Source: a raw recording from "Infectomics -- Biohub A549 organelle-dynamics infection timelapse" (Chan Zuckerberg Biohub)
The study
Live A549 human lung adenocarcinoma cells carrying fluorescent reporters were imaged in 3D over time on Mantis, a correlative label-free and light-sheet microscope. With this marker, 81 fields were filmed in each of three wells: uninfected (B2), dengue virus at MOI 5 (B3) and Zika virus at MOI 5 (B4). The collection records cell and organelle dynamics during infection; this field was not chosen for what it shows and may be uneventful.

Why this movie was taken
It is one field of Zika well B4. Left: fluorescence, green = CAAX-mScarlet (plasma membrane), magenta = H2B-IFP (nucleus). Right: label-free phase of the same field, one plane. No channel reports which cells are infected. 11 frames, 120 min apart, 5 to 25 h after infection (taking the archive's 'hours post perturbation' as the first frame); 0.260 µm per pixel. Fluorescence is a projection that may not span the cells' whole depth, reduced in size, gamma 0.7, fixed contrast; the brightest parts can saturate. No bleaching, drift or focus correction was added. Fields of one well can overlap, so they are not independent replicates.

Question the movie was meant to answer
What, if anything, changes in the cells' shape, membrane, nuclei, number and phase appearance over this period in the Zika well, and does it differ from the uninfected and dengue wells?

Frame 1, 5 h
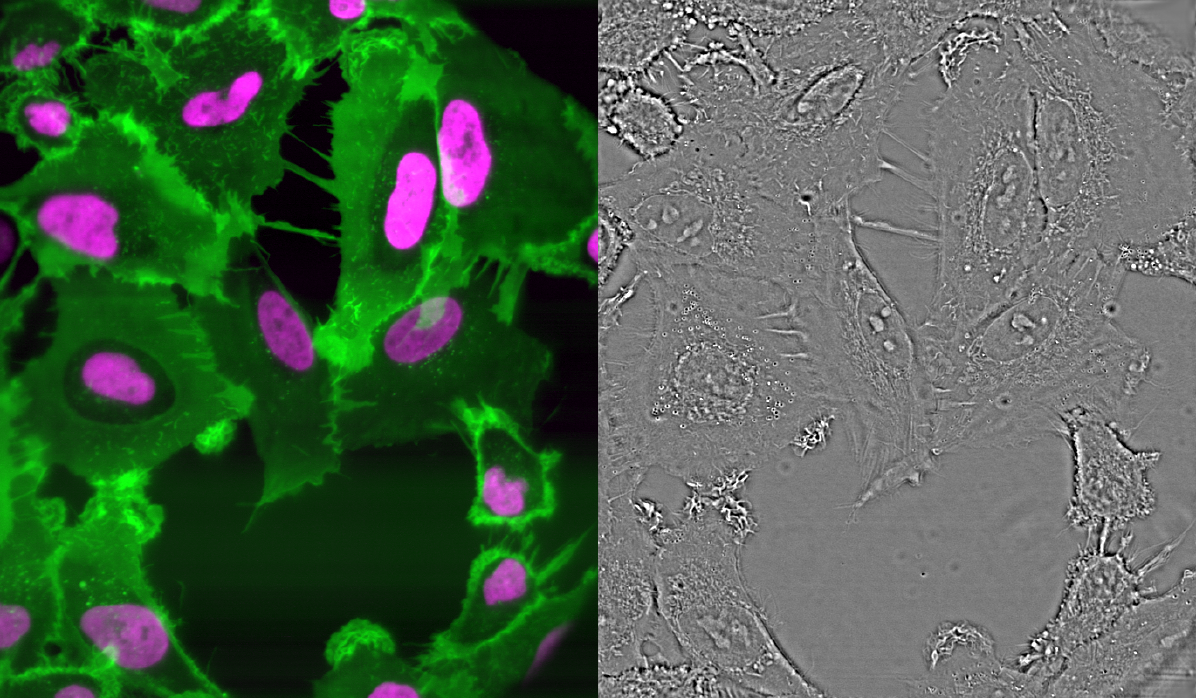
These are A549 cells, a lung adenocarcinoma line of epithelial origin, which spread on the substrate, crawl, divide and make contacts with their neighbours. CAAX-mScarlet is held by its lipid tail in the inner leaflet of the plasma membrane, so it brightens where membrane is folded, ruffled or overlapping. H2B-IFP marks chromatin, and phase adds nucleoli and cytoplasmic granules. Zika virus enters by endocytosis and replicates on remodelled ER membranes. Neither step is labelled, so the movie can test only downstream effects: rounding, vacuolation, nuclear deformation, failed division or death. In other work, Zika can swell the ER into vacuoles (PMC6971992), and in A549 cells its replication vesicles had gathered on one side of the nucleus in about 80% of infected cells by 24 h (PMC13288479).

At 5 h, most cells are well spread and in interphase, with smooth nuclei, clear nucleoli and no condensed mitotic chromosomes. Thin membrane strands bridge a gap between central cells, probably retraction fibres or persisting contacts left as the cells moved apart, and ruffles mark active edges. The layer is incomplete, leaving cells room to migrate. Two compact cells beside the large open area are less spread. One cell has small round granules around its nucleus, possibly lipid droplets or endolysosomes, and another has a bent nucleus. At this early time, such variation is better treated as baseline than as infection.

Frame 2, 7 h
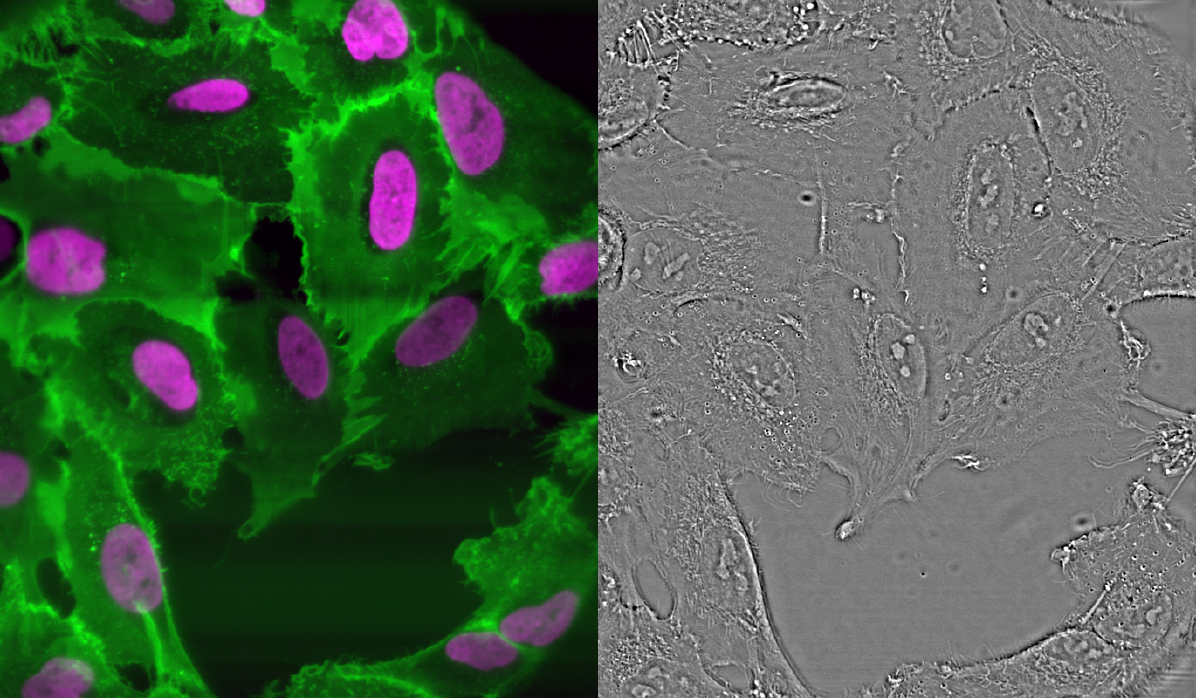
The cells are closing the gap at the centre of the layer by spreading into it. The upper cell and the notched-nucleus cell below it have pushed flat sheets toward the tall cell opposite, leaving only a small hole where membrane strands had spanned open substrate. Actin-driven lamellipodia probably power this, and CAAX-mScarlet is bright along the new borders, where membranes likely overlap or ruffle. The strands may therefore have been contacts that guided spreading, so the earlier idea that these cells were moving apart is less certain.

The upper cell's bent nucleus is now a smooth ellipse, which favours a reversible mechanical deformation over lasting viral damage. The two compact cells by the large open area are no longer there in that form. Flatter, ruffled cells lie nearby, probably the same ones after spreading, though two hours is too long to be sure. The perinuclear granules persist without obvious vacuolation, and no mitosis or death is visible. Nothing here points specifically to Zika.

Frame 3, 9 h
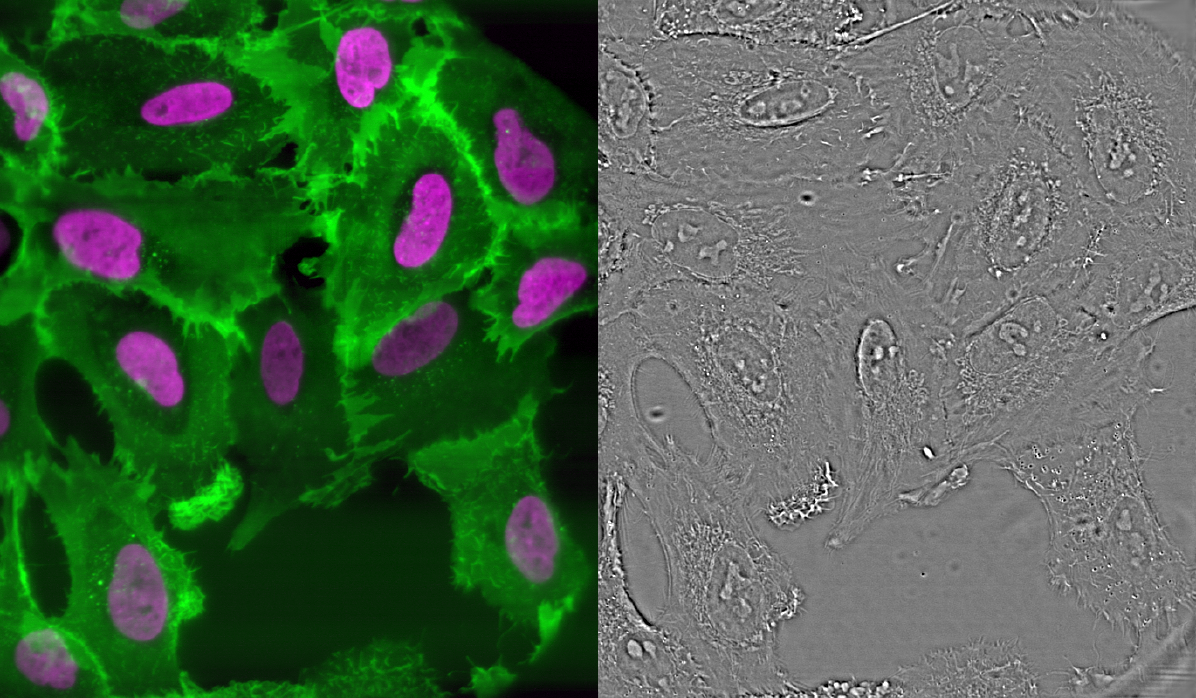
The cells keep closing the central gap while shifting past one another and loosening elsewhere, the ordinary give-and-take of motile epithelial cells in an incomplete layer. The notched-nucleus cell and the tall cell have narrowed the gap to a small opening, with a fragment of membrane inside it that is probably a protrusion tip or a shed remnant. Below them, one cell's frayed edge has become a thick ruffle, intense in CAAX-mScarlet and rough in phase, suggesting that protruding membrane is folding back instead of adhering. An oval gap has opened beside this cell, and its lower neighbour has broadened and ruffles toward open substrate.

On the opposite side, a spread cell has advanced into the open area, probably one of the pair previously at its edge. The cell near the upper outer edge now has a nucleus with a narrow lobe, and the tall cell's nucleus is indented. Squeezing or cytoskeletal tension could explain both, though early infection cannot be excluded. No cell is visibly dividing, dying or strongly vacuolated.

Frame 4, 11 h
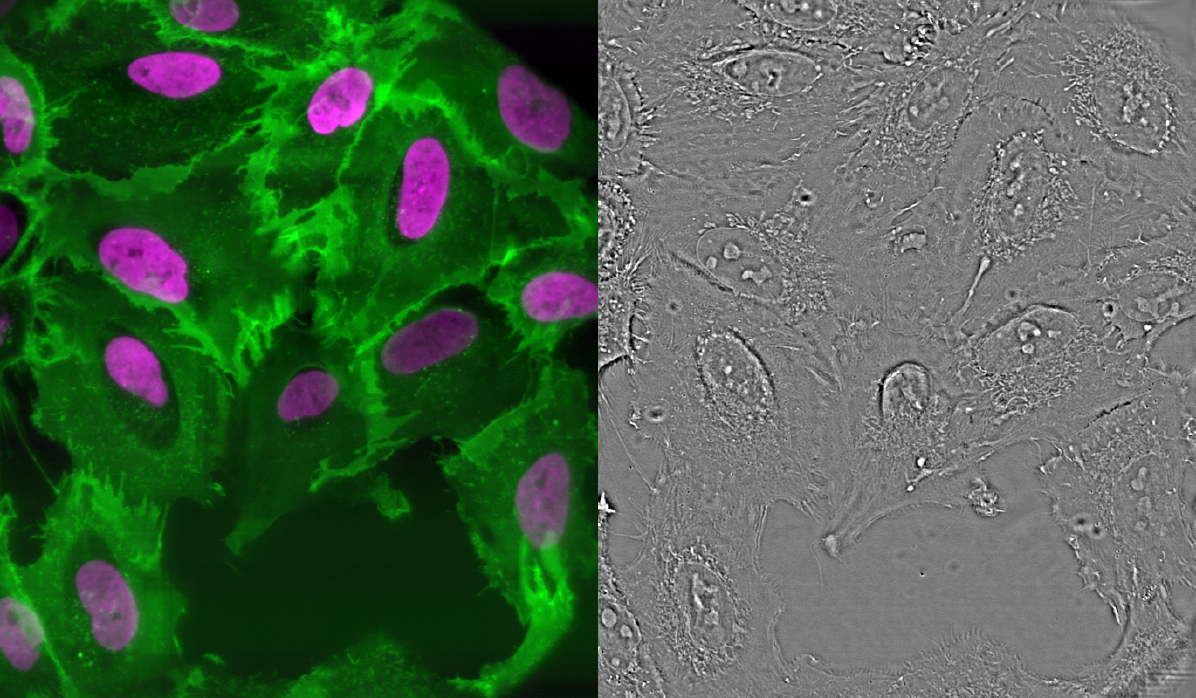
The cells have almost sealed the central gap, leaving only a thin sliver. The notched-nucleus cell has carried its nucleus toward that junction, consistent with its body following the sheet it extended. CAAX-mScarlet marks broad, toothed borders there, where membranes probably overlap. The oval gap has shifted rather than simply closed: the large spread cell has advanced across its inner part, while the open space has moved toward the left margin and joined the slit below, with a taut membrane fibre left across it. The thick ruffle has gone, so that edge had not failed permanently. The lower right cell has drawn a bright tapered extension along the open area, perhaps a trailing tail.

The narrow nuclear lobe near the upper outer edge has resolved into a smooth oval, and the tall cell's nucleus has straightened, both favouring reversible mechanical strain over lasting injury. The dim-nucleus cell beneath the closing gap is now the one to watch: its nucleus has turned, shortened and shifted toward the free edge, with a curved rim and a thin crescent low in CAAX signal on its upper side. Nuclear repositioning or early rounding could explain this; a perinuclear vacuole is possible but unproven. No mitosis or death is visible.

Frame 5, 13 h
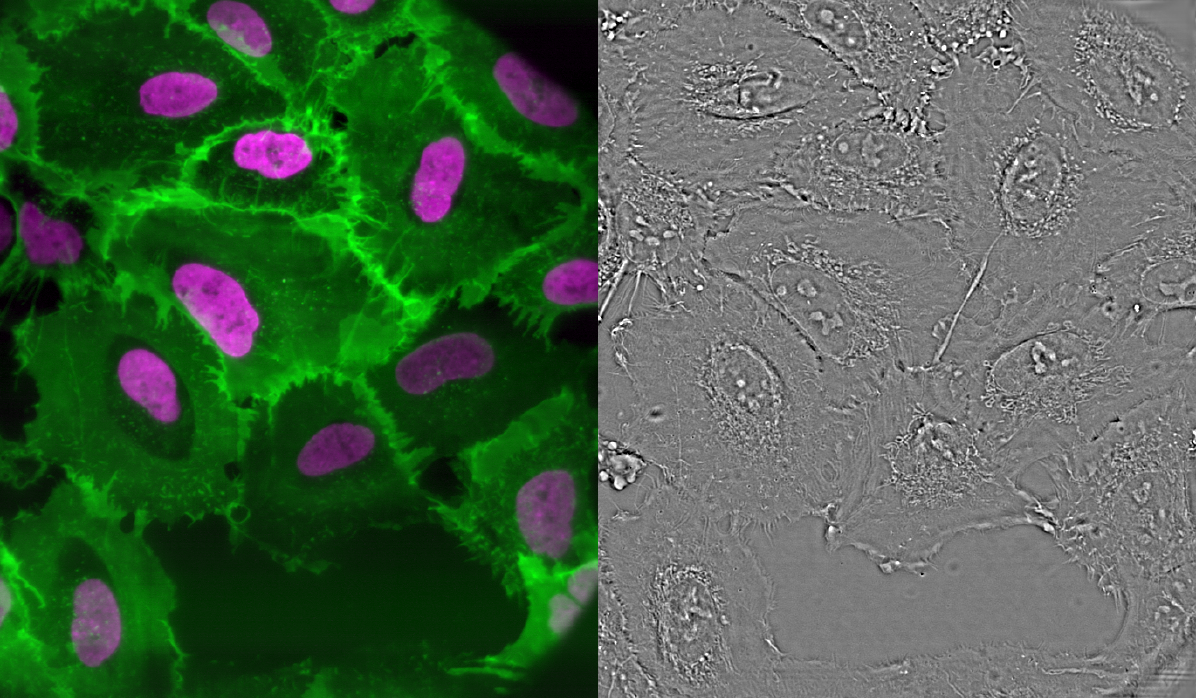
The cells have sealed the central gap, and the layer is now redistributing its space. The notched-nucleus cell has spread and carried its large nucleus further toward the junction, while the bright-nucleus cell above it has pulled back into a compact body. CAAX-mScarlet outlines that cell almost all round, with fibres at its edge, consistent with retraction and folded or overlapping membrane. Its nucleus has become lobed, probably as the cell contracted between neighbours; its nucleoli remain visible, so it has not clearly entered mitosis.

The dim-nucleus cell flagged at 11 h has lengthened its nucleus, lost the crescent, and replaced its narrow point with a broad sheet facing the open area. That favours transient repositioning over a lasting vacuole or progressive rounding.

Near the left margin, a cell with a lobed nucleus, small gaps and taut fibres has come into view, probably under tension. Below it, in the gap at the margin, sits a small phase-dense body about 12 µm across with round blebs, a faint CAAX outline and no H2B in view. It could be the edge of a dying or briefly rounded cell, or a shed fragment, so it is a possible first sign of death but not a proven one. No division is clear.

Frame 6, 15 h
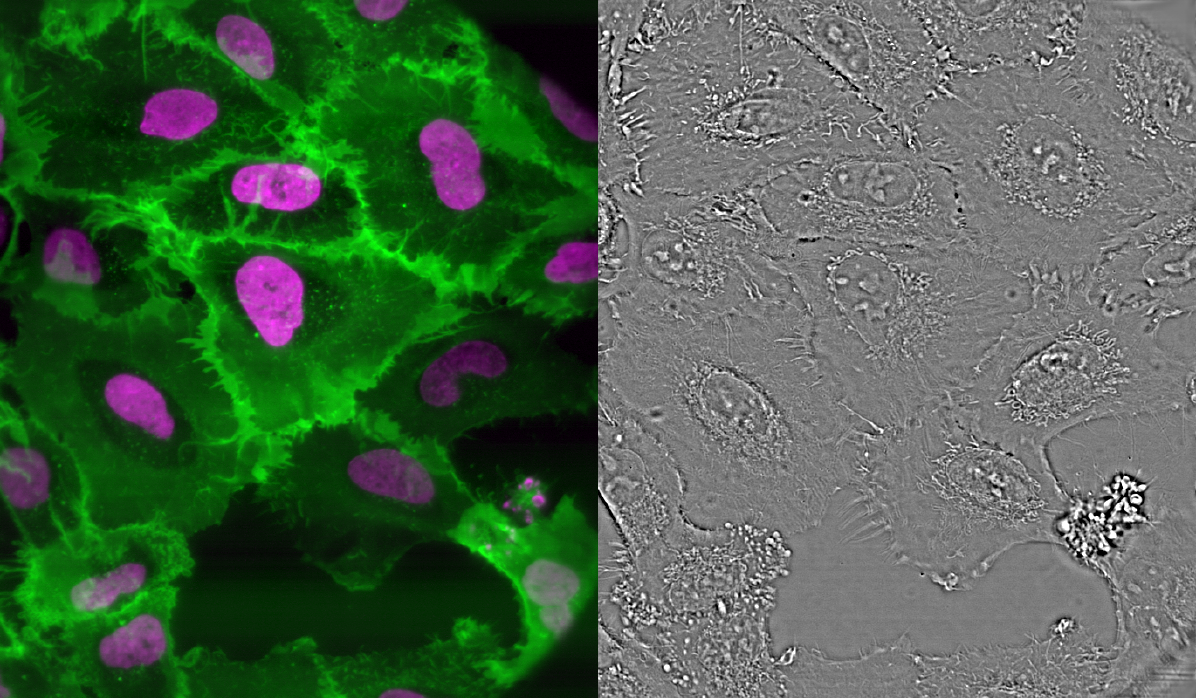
A cell bordering the lower open area has probably died, the first clear death here. H2B is scattered in small clumps within a phase-dense, blebbed cluster, consistent with apoptosis. The spread cell just above the pale-nucleus cell is missing, making it the likely victim, and open substrate now lies beside the remains. Zika can trigger apoptosis, but one death could also be background turnover.

The cell just above this site has bent its mildly curved nucleus into a deep C around a CAAX-poor zone, with phase granules and threads crowded nearby. Its total H2B signal has fallen by about a third since 13 h while most neighbours held theirs, and phase still shows a broader oval than the C. Part of the nucleus may therefore have been pushed out of the imaged depth by crowded organelles, not only bent. A viral replication compartment is possible, though a displaced centrosome and Golgi or mechanical strain could do the same; earlier deformations reversed, so persistence matters.

The bright-nucleus cell has a smoother nucleus in a compact body, again favouring reversible strain. At lower left, two smaller nuclei occupy the area of one, with a ruffled, granular cell beside the gap; division or arrival of a neighbour could explain this.

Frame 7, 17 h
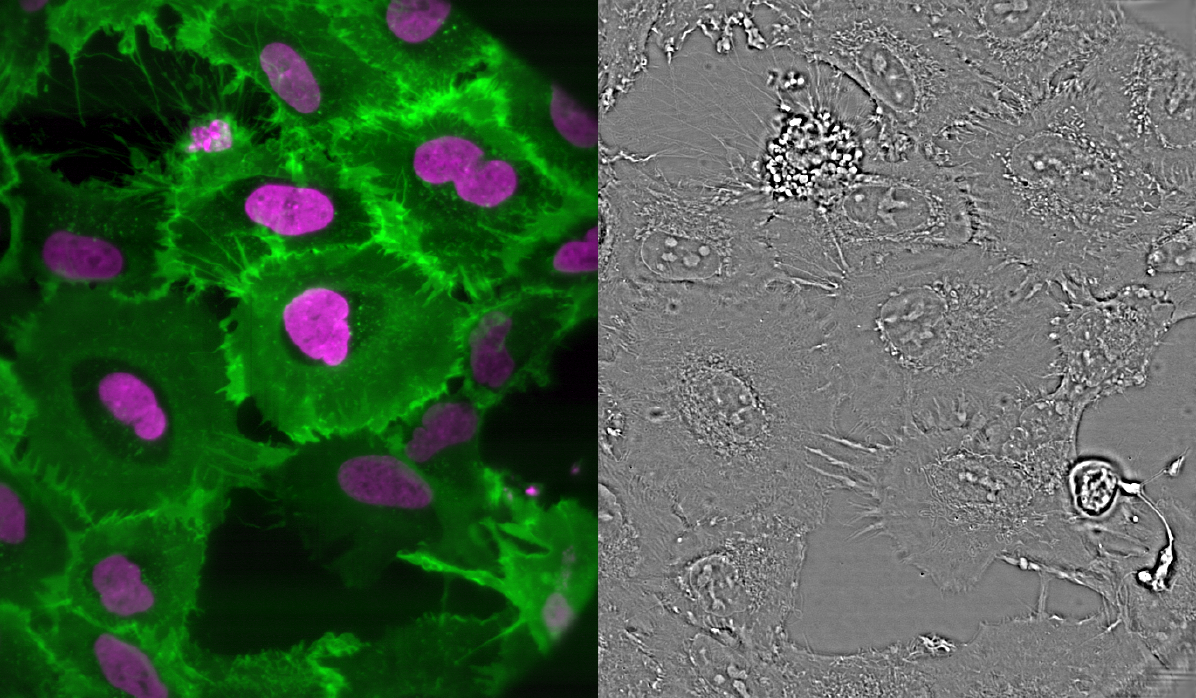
A second cell has died, and quickly: the spread cell at the upper left, with a smooth interphase nucleus at 15 h, is now a contracted, phase-dense cluster of blebs around a shrunken nucleus packed into bright H2B clumps. That combination strongly suggests apoptosis. Retraction fibres radiate across the substrate it vacated, so its body pulled in while its adhesions held. The first victim's remains are now mostly a rounded body with a stringy tail and a few H2B specks. Two deaths in 4 h fit Zika-induced killing, but without an infection marker they do not establish it.

The C-shaped nucleus has been replaced by two smaller, similarly dim nuclei in compact, granular cells, probably daughters of an unseen mitosis. Their H2B signals are nearly equal and together match the single nucleus at 13 h, before it curved, as a division would give; a neighbour moving in is still possible. If the cell did divide, whatever bent its nucleus had not blocked mitosis.

The tall cell's nucleus has pinched into two lobes, probably by mechanical constriction, while the notched-nucleus cell has CAAX puncta beside its indentation, probably endosomes or Golgi.

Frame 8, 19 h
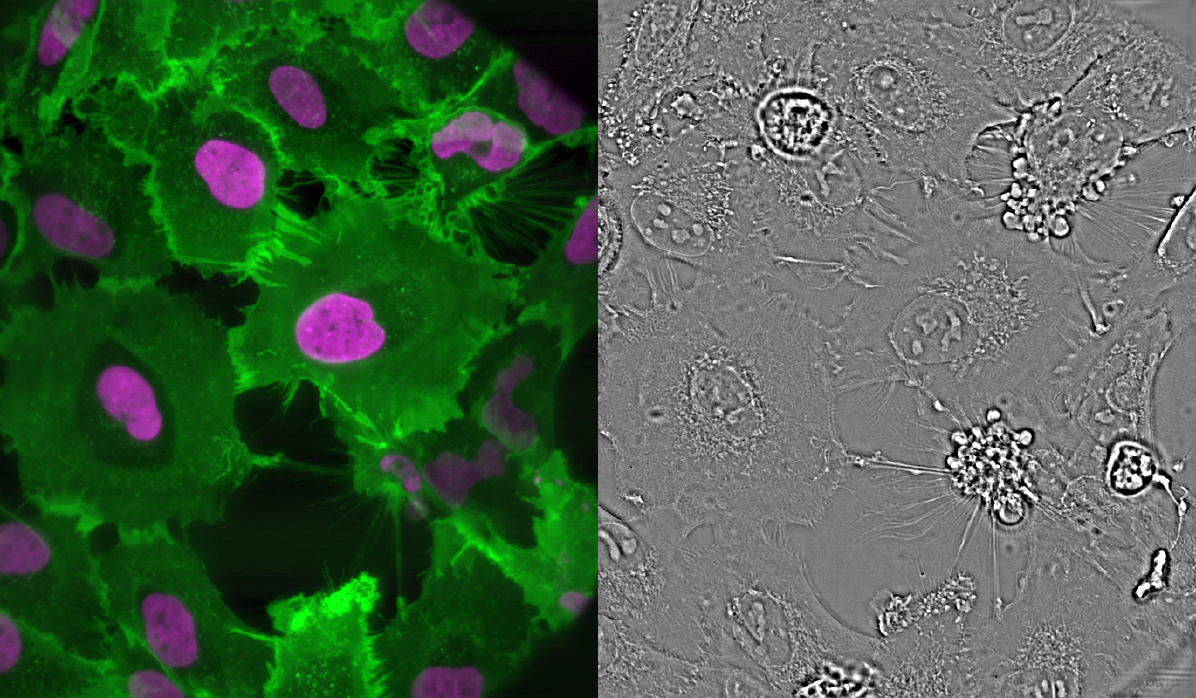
Death is now spreading through the field: a third cell has died and a fourth looks to be starting. The dim-nucleus cell followed since 11 h, well spread at 17 h, is now a blebbed, phase-dense cluster with a shrunken, fragmented nucleus. Its retraction fibres span the substrate it left, so it probably contracted faster than its adhesions released, as in apoptosis. The tall cell has also pulled in, with CAAX-mScarlet-lined blebs along one edge and fanned retraction fibres. Its nucleus has bent from two lobes into a horseshoe, but its chromatin is not clumped, so recovery remains possible. A further phase-dense body has appeared at the lower margin with no H2B in view, probably the remains of a cell that died outside the field.

The two dim nuclei beside the open area are now deeply curved or lobed. A replication compartment beside the nucleus could indent them, though mechanical strain remains possible. Neighbours have spread into the second victim's space, leaving a rounded body without clear H2B, while the bright-nucleus and notched-nucleus cells remain well spread. Loss on this scale makes Zika-induced killing more plausible, but only the control wells can test it.

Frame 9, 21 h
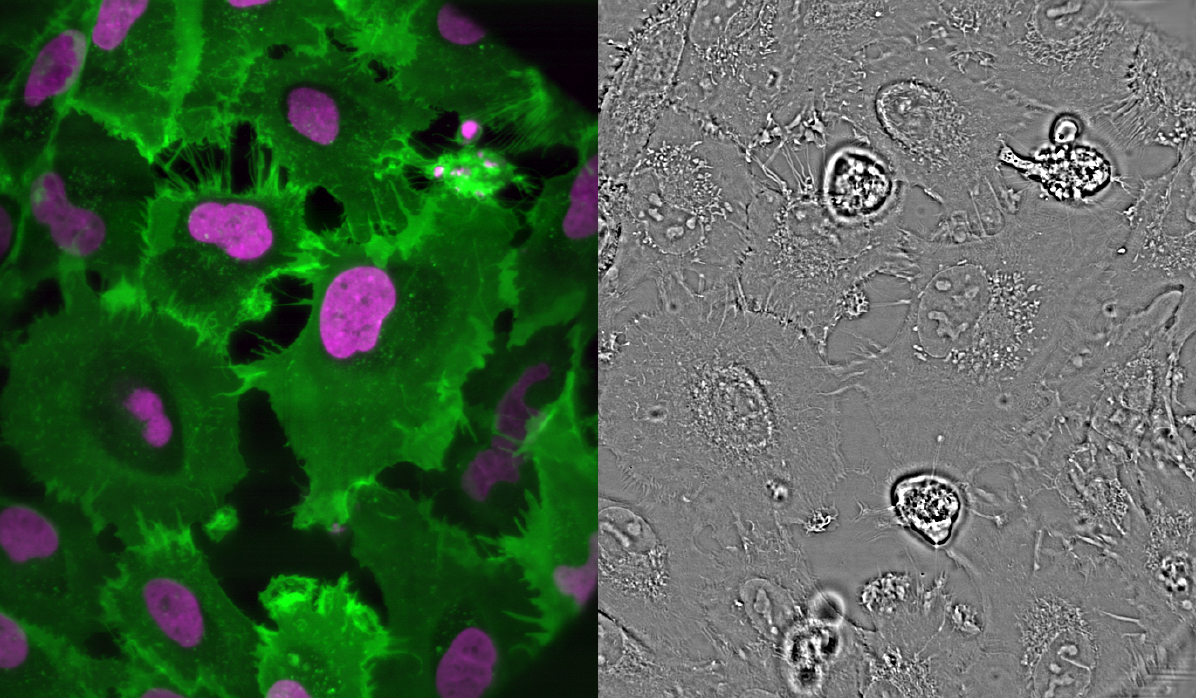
The tall cell did not recover: it has died, the fourth clear death. Its blebbed body has collapsed into a compact, phase-dense mass bright in CAAX-mScarlet, and the horseshoe nucleus has broken into condensed H2B clumps, one in a separate rounded body, as expected of apoptosis. The third victim's bleb cluster has become a rounded body with little H2B signal, and neighbours are spreading into the space left by both. The body from the lower margin now lies over the layer with a round bleb attached and still no H2B, so these remains can be carried across living cells.

The notched-nucleus cell has pushed toward the tall cell's former place, its nucleus turning as it moved. The bright-nucleus cell has shifted away from its upper neighbours, leaving stretched retraction fibres, and its nucleus is now indented. In the big spread cell to the left, total H2B signal has dropped by about 60% in 2 h, leaving a pinched bright part within the CAAX-poor zone. Faint H2B still extends beyond it and phase still shows a full oval nucleus, so part of the nucleus has probably tilted or lifted out of the imaged depth rather than shrunk. Both dim nuclei remain curved or lobed. Perinuclear viral remodelling could displace or indent nuclei, but migration and tension remain alternatives; these spread cells show no blebbing or clumped chromatin.

